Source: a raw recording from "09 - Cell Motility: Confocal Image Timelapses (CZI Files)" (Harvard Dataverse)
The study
Live cells with a constitutive red reporter were imaged hourly in hydrogels (3D culture inferred) to track motility. Conditions are Control, Stiff and CondMed (inferred: untreated, stiffened gel, conditioned medium), each with three gels and three fields per gel, in four sessions. Species, cell type and gel composition are not stated.

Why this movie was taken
It is one field of many (Control, gel 1, field 3, first session), not chosen for what it shows. Left, grey: red reporter, maximum projection of 27 confocal planes (nominal step 5.67 µm). Right: the same signal in red over brightfield, middle plane only, used by the authors to track gel drift. Each panel shows the same 639 µm field, 1.07 µm per pixel. There are 11 frames 1 h apart, labelled hours 2-12; what hour 0 marks is unknown. Contrast is fixed within the movie, and the brightest parts saturate. Drift in xy and focus is uncorrected: motion shared by the whole field is gel or stage drift, and cells may brighten or fade by changing depth. Depth movement is lost in the projection. Brightfield objects without red may lie outside the imaged depth. Large round outlines are unidentified.

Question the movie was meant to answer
Do cells in the control hydrogel move or change shape over these hours, and how much, once shared drift is set aside?

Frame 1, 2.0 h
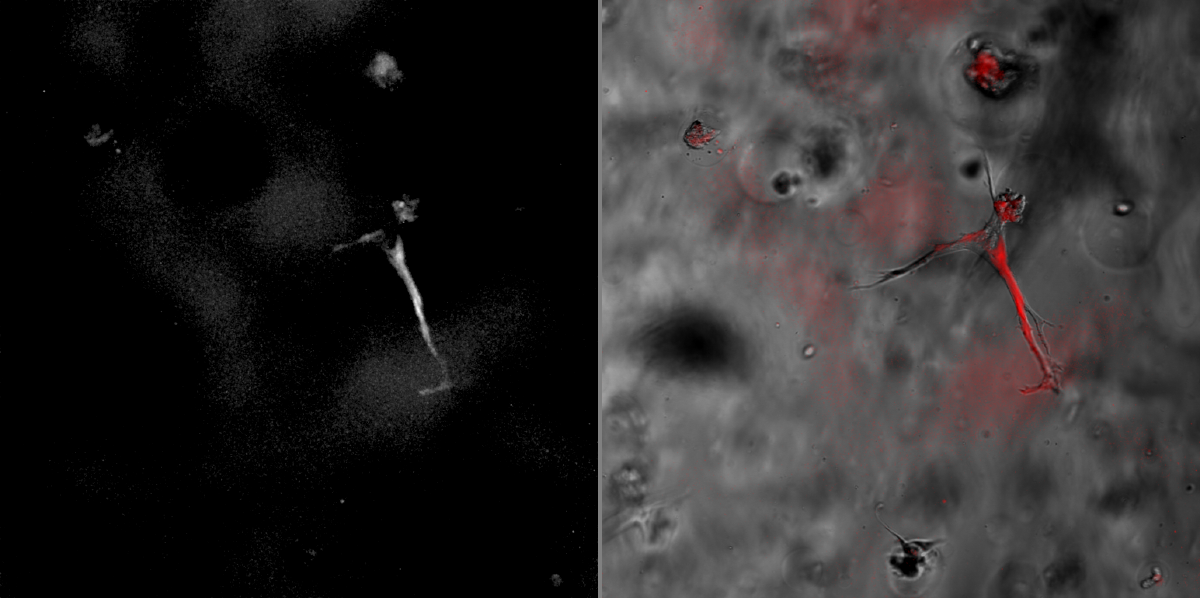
These are reporter-expressing cells living inside a hydrogel, where moving is a mechanical problem. In other 3D matrices, a spread cell pushes out actin-driven protrusions, grips the network through integrins, pulls with actomyosin, and must squeeze through or degrade the mesh before its body can follow. Hourly imaging will test whether cells in the untreated gel do this, or only reshape their arms while staying put.

At 2 h the cells are already in very different states. One is strongly polarised: its reporter-filled body runs roughly 175 µm as a narrow spindle, ending in a bent, branched tip that probably probes or grips the gel. At the other end it meets a second arm, which brightfield follows well beyond the dim reporter, so thin processes are under-reported by fluorescence. A compact, ragged reporter-positive mass sits at this junction; it could be a neighbouring cell, a rounded part of the same cell, or a dying remnant, so the cell count here is uncertain. Other reporter-positive cells are compact and irregular, having not spread, or having retracted or died. Near the lower edge, a dark body bears spiky processes with almost no reporter. The broad diffuse haze is probably out-of-focus fluorescence. One frame shows shape, not movement.

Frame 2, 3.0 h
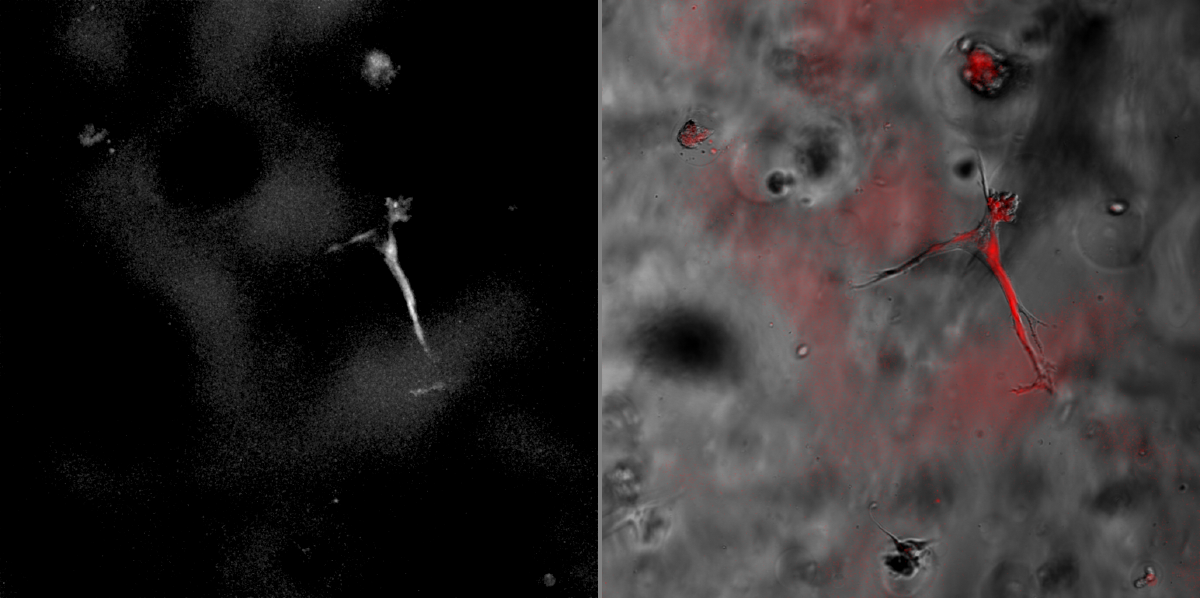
The spread cell holds its position and probably redistributes its contents within an existing shape. Its body, the compact cells and small gel particles all shift sideways together by about 6 µm, so that motion is drift rather than migration.

Within the spread cell, the reporter is now strongest in the swollen end near the junction. The distal stretch leading to the branched tip has dimmed, although brightfield still shows that process in place. Cytoplasm may be draining from the distal arm toward the junction, perhaps under actomyosin contraction, while the tip stays attached; a depth shift or thinning of the arm could look similar. The side arm's far end may have drawn in slightly relative to the gel, but only by several micrometres.

A faint reporter bridge now links the spindle to the ragged mass. This favours a physical connection but does not separate one cell from two touching cells. The compact cells still have not spread.

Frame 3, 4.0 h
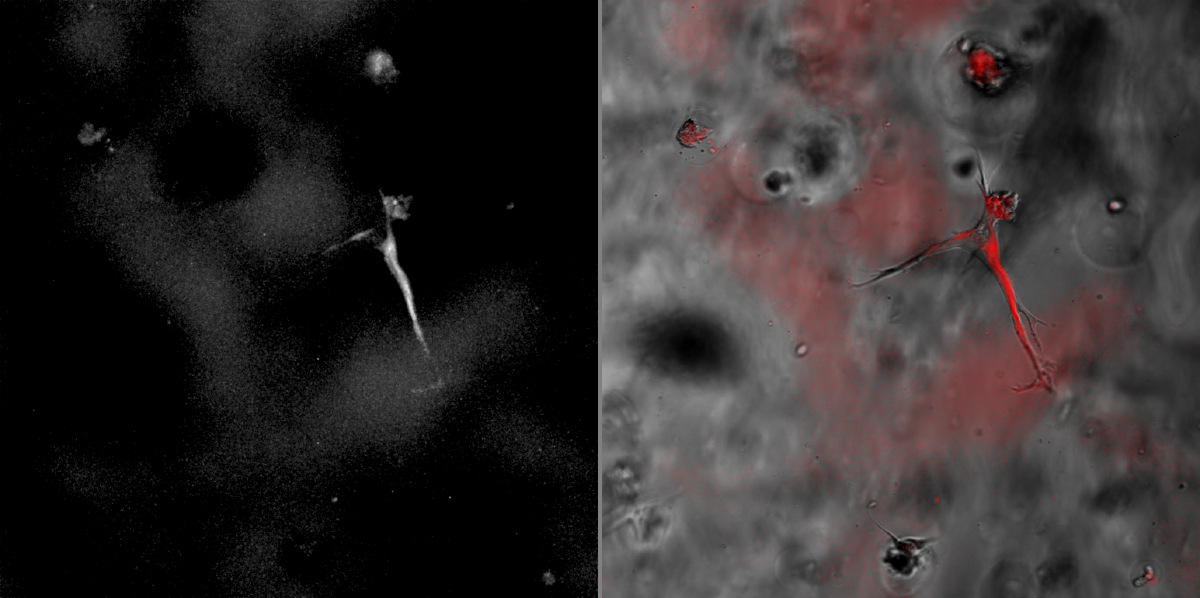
The spread cell stays anchored while its cytoplasm probably keeps shifting away from the branched tip and toward the junction. Reporter in the tip fades further, yet brightfield shows the distal process still in place. At the opposite end, the bridge beside the ragged mass is stronger, and reporter now reaches a short way into the thin process beyond it. That process was already visible in brightfield, so the cell is filling an existing arm rather than growing a new one. This continuous path suggests the process belongs to the spread cell and runs past the mass, which may be a separate body stuck to it.

In the side arm, a small distal swelling has given way to a faint taper, consistent with contents moving along it. Because the cell is sharp in the middle plane of a deep stack, a depth shift now seems a weaker explanation than I suggested at 3 h; thinning remains possible.

Shared drift is only a few micrometres, and the compact cells remain unspread.

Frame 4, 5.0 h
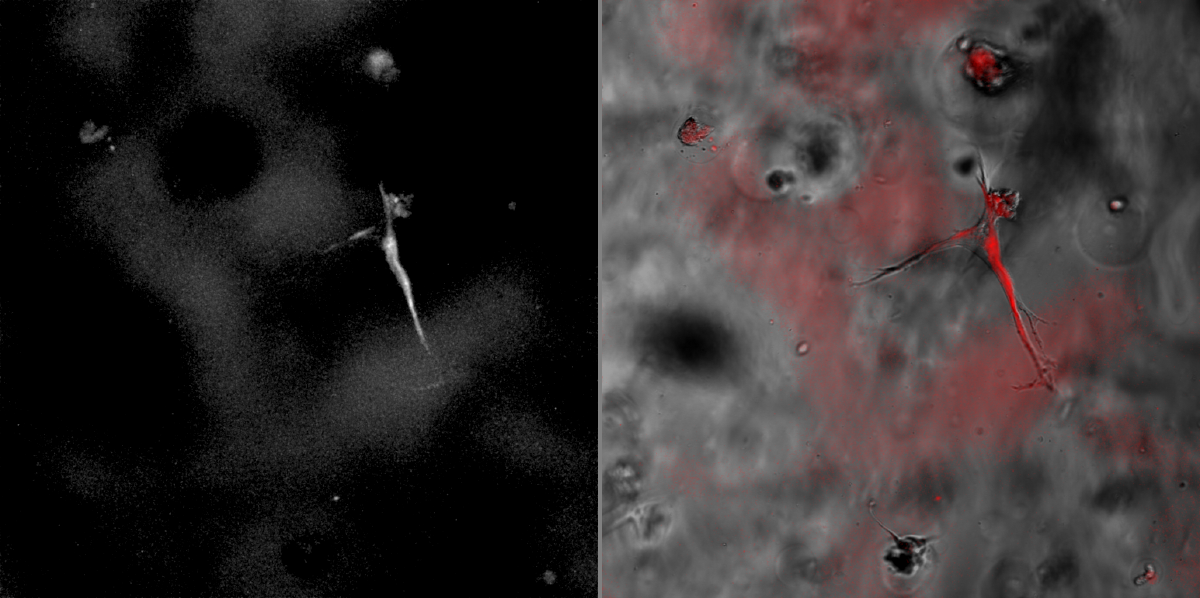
The spread cell keeps shifting its contents toward the end beside the ragged mass while its arms hold their grip. Reporter in the process running past the mass is now brighter and continuous with the body, and reaches roughly 5-10 µm farther. The swollen shoulder of the spindle moves a few micrometres the same way, whereas the mass and nearby particles shift only about 1-2 µm. This is therefore probably real internal transport, perhaps the start of body translocation, driven by actomyosin contraction behind or traction ahead.

The branched tip keeps only a trace of reporter and the side arm is faint and patchy, yet brightfield shows both still in place. The cell has thus not released its old attachments, so any net migration remains very small.

Near the lower edge, the dark body keeps the thin, curved process it already had at 2 h, ending beside a gel particle roughly 45-50 µm away. It shows no clear growth or retraction this hour. The other compact cells remain unspread.

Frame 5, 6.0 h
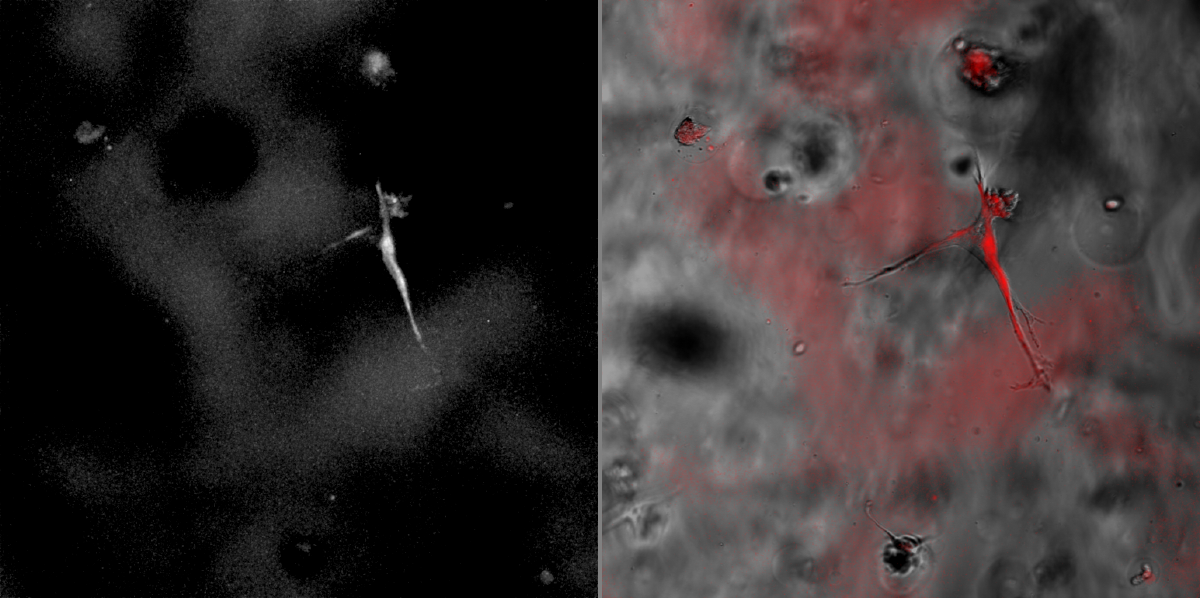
The spread cell is gathering its contents toward the junction while its anchors hold. The back of the bright, reporter-filled stretch in the long arm retreats about 15 µm toward the body, as large a step as at 3 h, and the body brightens as the arm loses signal. The branched tip stays anchored, so cytoplasm is probably leaving a gripped arm, as contraction from behind or traction ahead would produce.

The front of the cell does not advance to match. The process beside the ragged mass carries reporter more strongly toward its tip but has not lengthened, and the swollen shoulder keeps its place. The body is therefore compacting from its rear rather than moving as a whole.

In brightfield the side arm continues a gradual slimming, and its tip lies about 5 µm farther out after subtracting the 3-4 µm sideways drift shared by particles and compact cells. That roughly restores the reach it had before the small draw-in at 3 h. It could be fresh protrusion at the tip, or a slight focus change revealing an existing end. The compact cells remain unspread.

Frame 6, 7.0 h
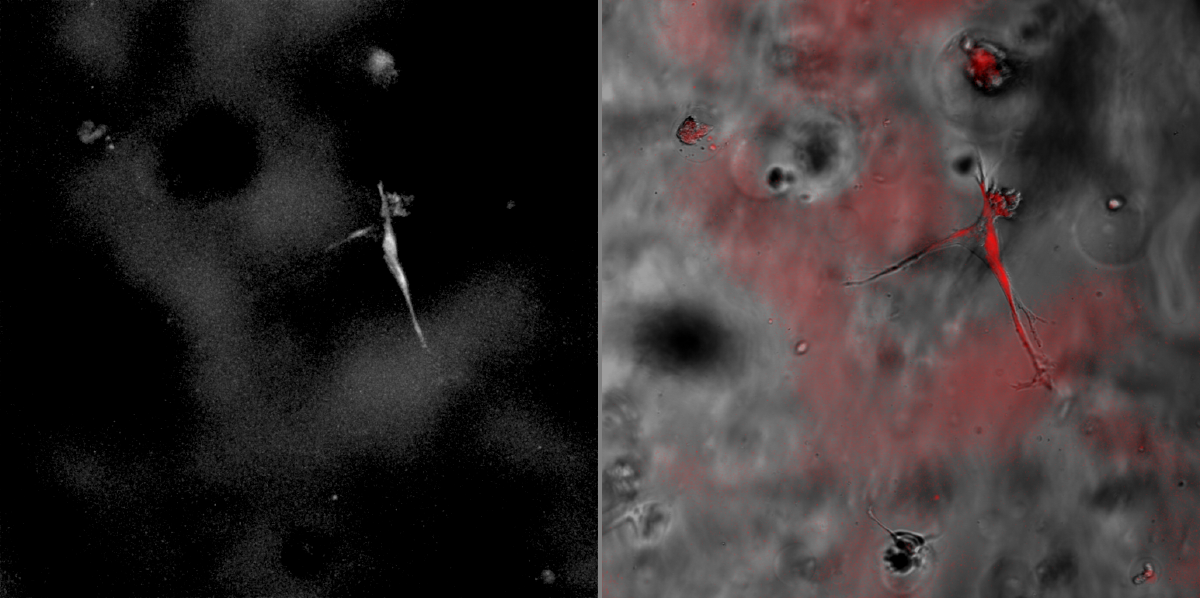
The spread cell is mostly holding still, with its arms gripping the gel, while its most distant arm probably goes on losing cytoplasm. After subtracting the roughly 2-3 µm sideways drift it shares with gel particles and compact cells, its shoulder, the process beside the ragged mass and the side-arm tip have not clearly moved. The arm has therefore kept the reach it gained at 6 h without adding to it. That fits a brief extension followed by stable attachment, although a one-time focus shift could leave the same result.

Toward the branched tip, the bright reporter now ends bluntly and the faint trace beyond it has dropped out of the projection. Brightfield still shows the process anchored, with weak reporter along part of it in the overlay, so this is thinning or draining, not release. A cell under balanced traction at several anchors would behave this way: tension persists, but no end lets go to permit migration.

Near the lower edge, the dark body changes shape: an arched second edge lifts between the bases of two of its processes. Membrane lifting or contraction in a living cell could do this, although a slight tilt could too. The other compact cells remain unspread.

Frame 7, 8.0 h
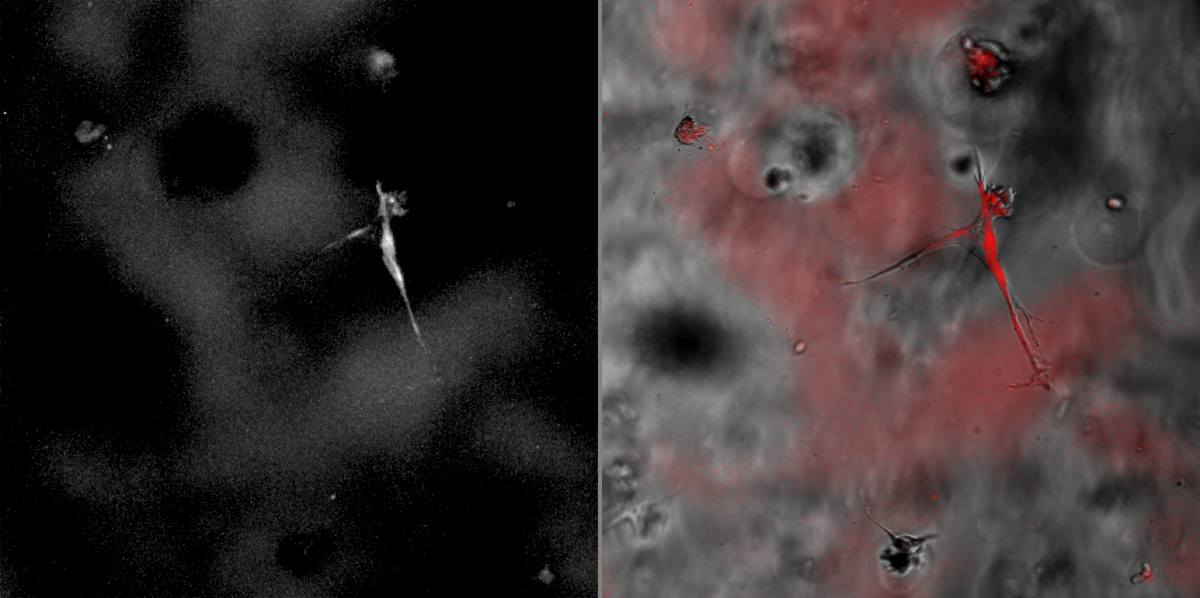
The spread cell keeps its anchors while cytoplasm moves out of its long arm and into its body and neck. Beside the ragged mass, the neck now carries a broader, stronger reporter signal, yet the process running past it gains no length. In the arm leading to the branched tip, the bulk of the reporter ends about 5 µm nearer the body, and the arm's share of the spindle's signal drops from about a quarter to under a fifth. Weak reporter at the branched tip is visible again in the projection, so its loss at 7 h was at least partly a threshold effect. This faint end says little about where most of the cytoplasm is.

The side arm slims as well: the dark swelling that brightfield has shown partway along it is much reduced, while the arm's tip stays in place. Its reporter patch has not moved outward, so the arm is losing bulk without new protrusion. The lost material may have gone toward the junction, but nothing here follows it directly.

The large compact cell near the upper edge has a slightly altered outline and lags the shared drift by about 2 µm. It may be reshaping or turning slightly, but it has not spread.

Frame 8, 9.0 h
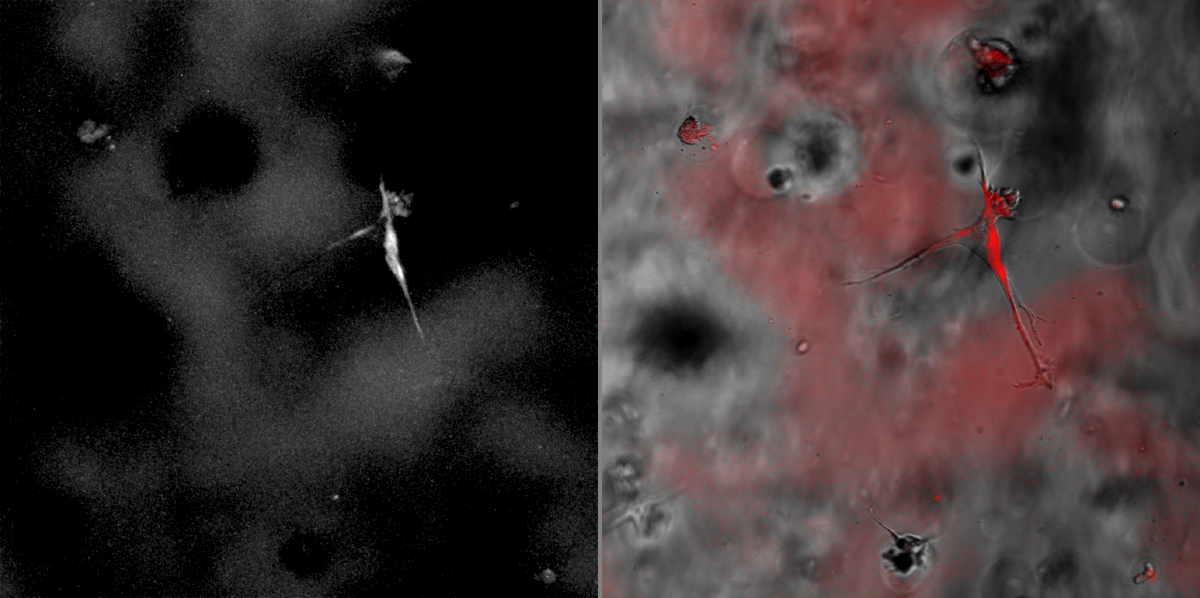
The spread cell keeps its grip while reporter-filled cytoplasm continues to leave the arm leading to the branched tip. The bulk of the reporter again ends about 5 µm nearer the body, the faint stretch beyond it shortens too, and the swollen body stays bright, yet brightfield shows the branched tip still anchored after subtracting about 3 µm of shared sideways drift.

At the opposite end, the cell begins to extend. In brightfield, the thin process beside the ragged mass now continues roughly 10 µm past its former tip, bending along a faint line in the gel, and its reporter reaches a few micrometres farther. Neighbouring gel features look unchanged, so a focus shift is a weaker explanation than protrusion. The side-arm tip only follows the drift.

The large compact cell near the upper edge changes more clearly: its reporter goes from a rounded patch to a pointed wedge, its body moves a few micrometres beyond the drift, and its signal weakens although the rest of the field has brightened. A living cell contracting or budding a short protrusion could do this, but so could passive rolling in a loose pocket that turns part of the signal behind its dark contents. It has not spread or formed a long arm.

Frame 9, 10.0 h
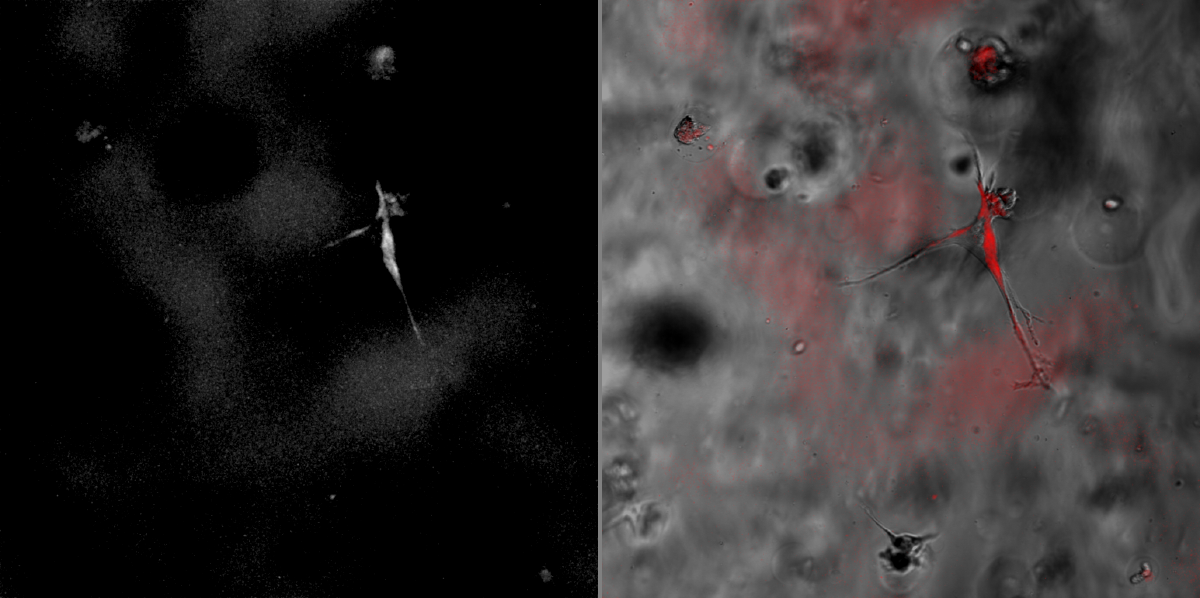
The spread cell remains anchored, and its long arm goes on emptying toward the body. All four control fields dim together this hour, so the overall loss of brightness is an imaging change. Within the cell, however, the back of the reporter-filled body lies about 5 µm nearer the junction, and the stretch of arm beside it has become a thin thread. A faint segment farther out looks slightly longer than at 9 h, but it holds little reporter and stands out more because the haze around it is weaker.

Beside the ragged mass, brightfield shows the thin process about 5 µm longer than at 9 h, while its reporter ends a few micrometres short of its former reach. A thin protrusion is probably extending ahead of the bulk cytoplasm. Reporter also spreads into a small flange at the neck, on the side facing the side arm, and the ragged mass carries a short spike about 15 µm long; a living cell could have put it out. After subtracting about 4 µm of shared drift, the branched and side-arm tips stay in place.

The upper compact cell's wedge has become rounded again, arguing against sustained protrusion; reversible contraction or passive rolling remains possible.

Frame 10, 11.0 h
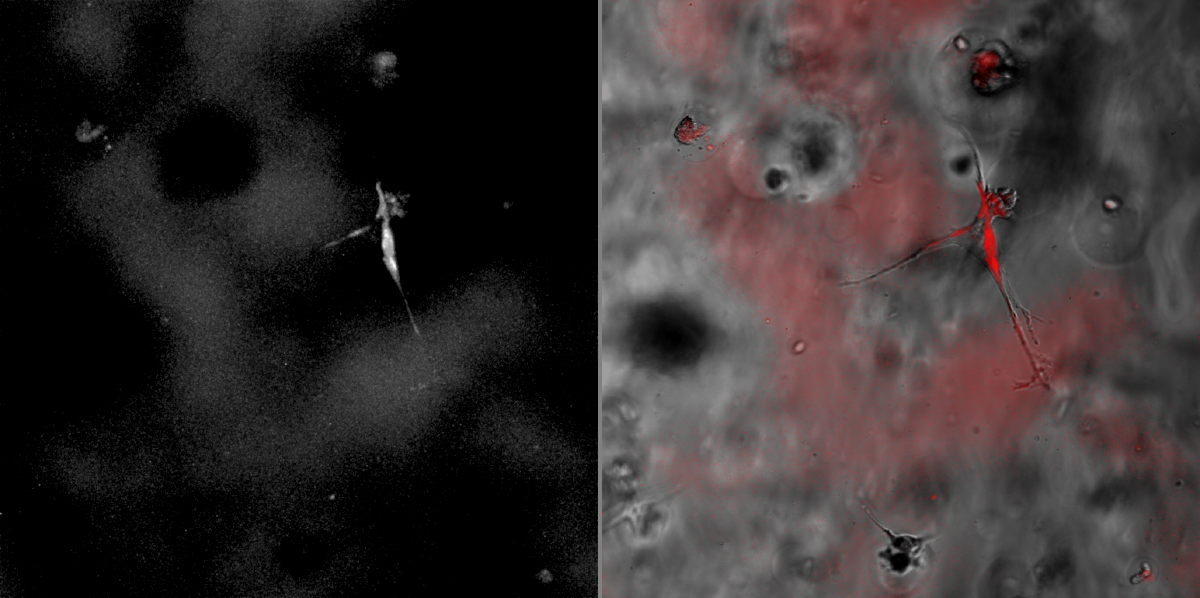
The spread cell keeps its anchors, and drift is near zero this hour, so its small internal changes are easier to trust. The haze and several compact cells brighten together, as they do in other control fields, which points to imaging rather than reporter synthesis. Despite this brighter view, the long arm holds an even smaller share of the reporter: under a tenth of the spindle's signal now lies in it, compared with more than half at 2 h. The weak patch that reappears at the branched tip shows the arm is still occupied, but only thinly. Gradual transfer of cytoplasm into the body fits this better than fading of the whole cell.

In brightfield, the thin process beside the ragged mass extends again, by roughly 5-10 µm, and follows the same curved line in the gel. Its reporter does not advance with it, so the new length is probably a slender protrusion with little cytoplasm.

The upper compact cell shifts about 5 µm while its neighbours stay put. With no protrusion gripping the gel, passive rolling or settling in a loose pocket seems at least as likely as active movement.

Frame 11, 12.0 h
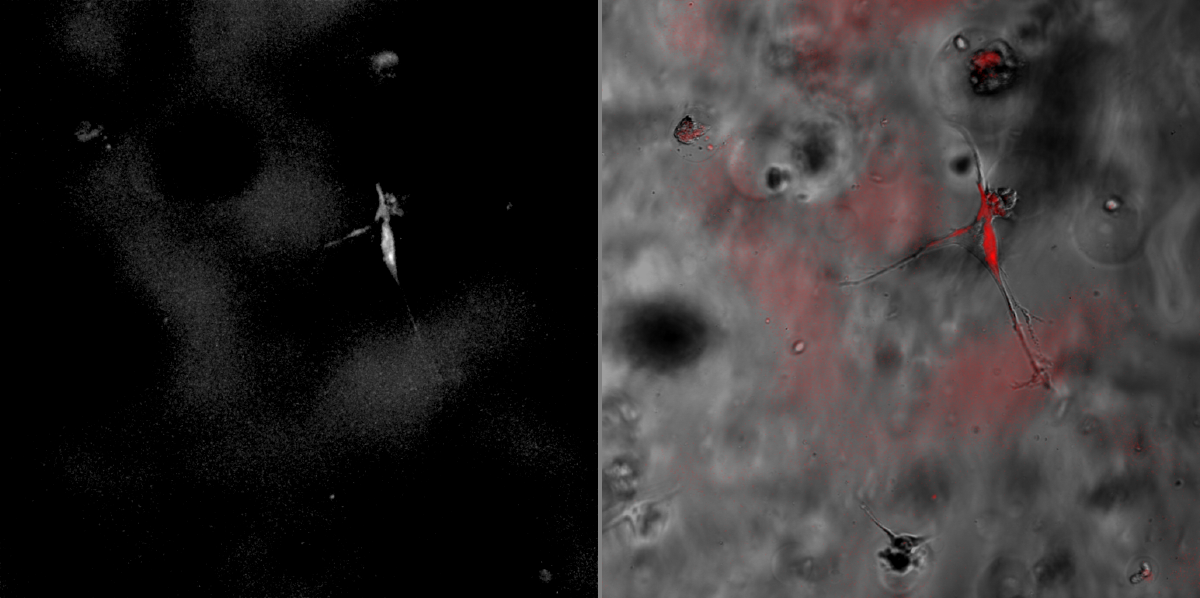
The spread cell ends the movie still gripping the gel with its arms, but with its contents gathered into a short, bright body beside the junction. Drift is again near zero. The back of that body moves about 8 µm nearer the junction this hour, its outline becomes a smoother spindle, and the long arm behind it is reduced to a broken, faint thread. The field dims as it did at 10 h, which makes the thread harder to see, but does not explain the retreat of the body's bright rear edge.

Brightfield shows the branched tip and side arm in place. The process beside the ragged mass has perhaps gained another few micrometres, where it merges with a line in the gel. The neck beside the mass keeps a small reporter-filled flange.

In the upper compact cell, the reporter patch shrinks to a bean-shaped cap and shifts only about 2 µm. Its signal has been falling since about 8 h, more than the field-wide changes explain. Leakage, rotation behind its dark contents or movement out of the imaged depth could each cause this.

Over ten hours, the centre of the spread cell's reporter moves about 40 µm along the cell, roughly 4 µm per hour, while its anchors hold. The cell has partly translocated its contents without releasing its rear. The compact cells never spread.

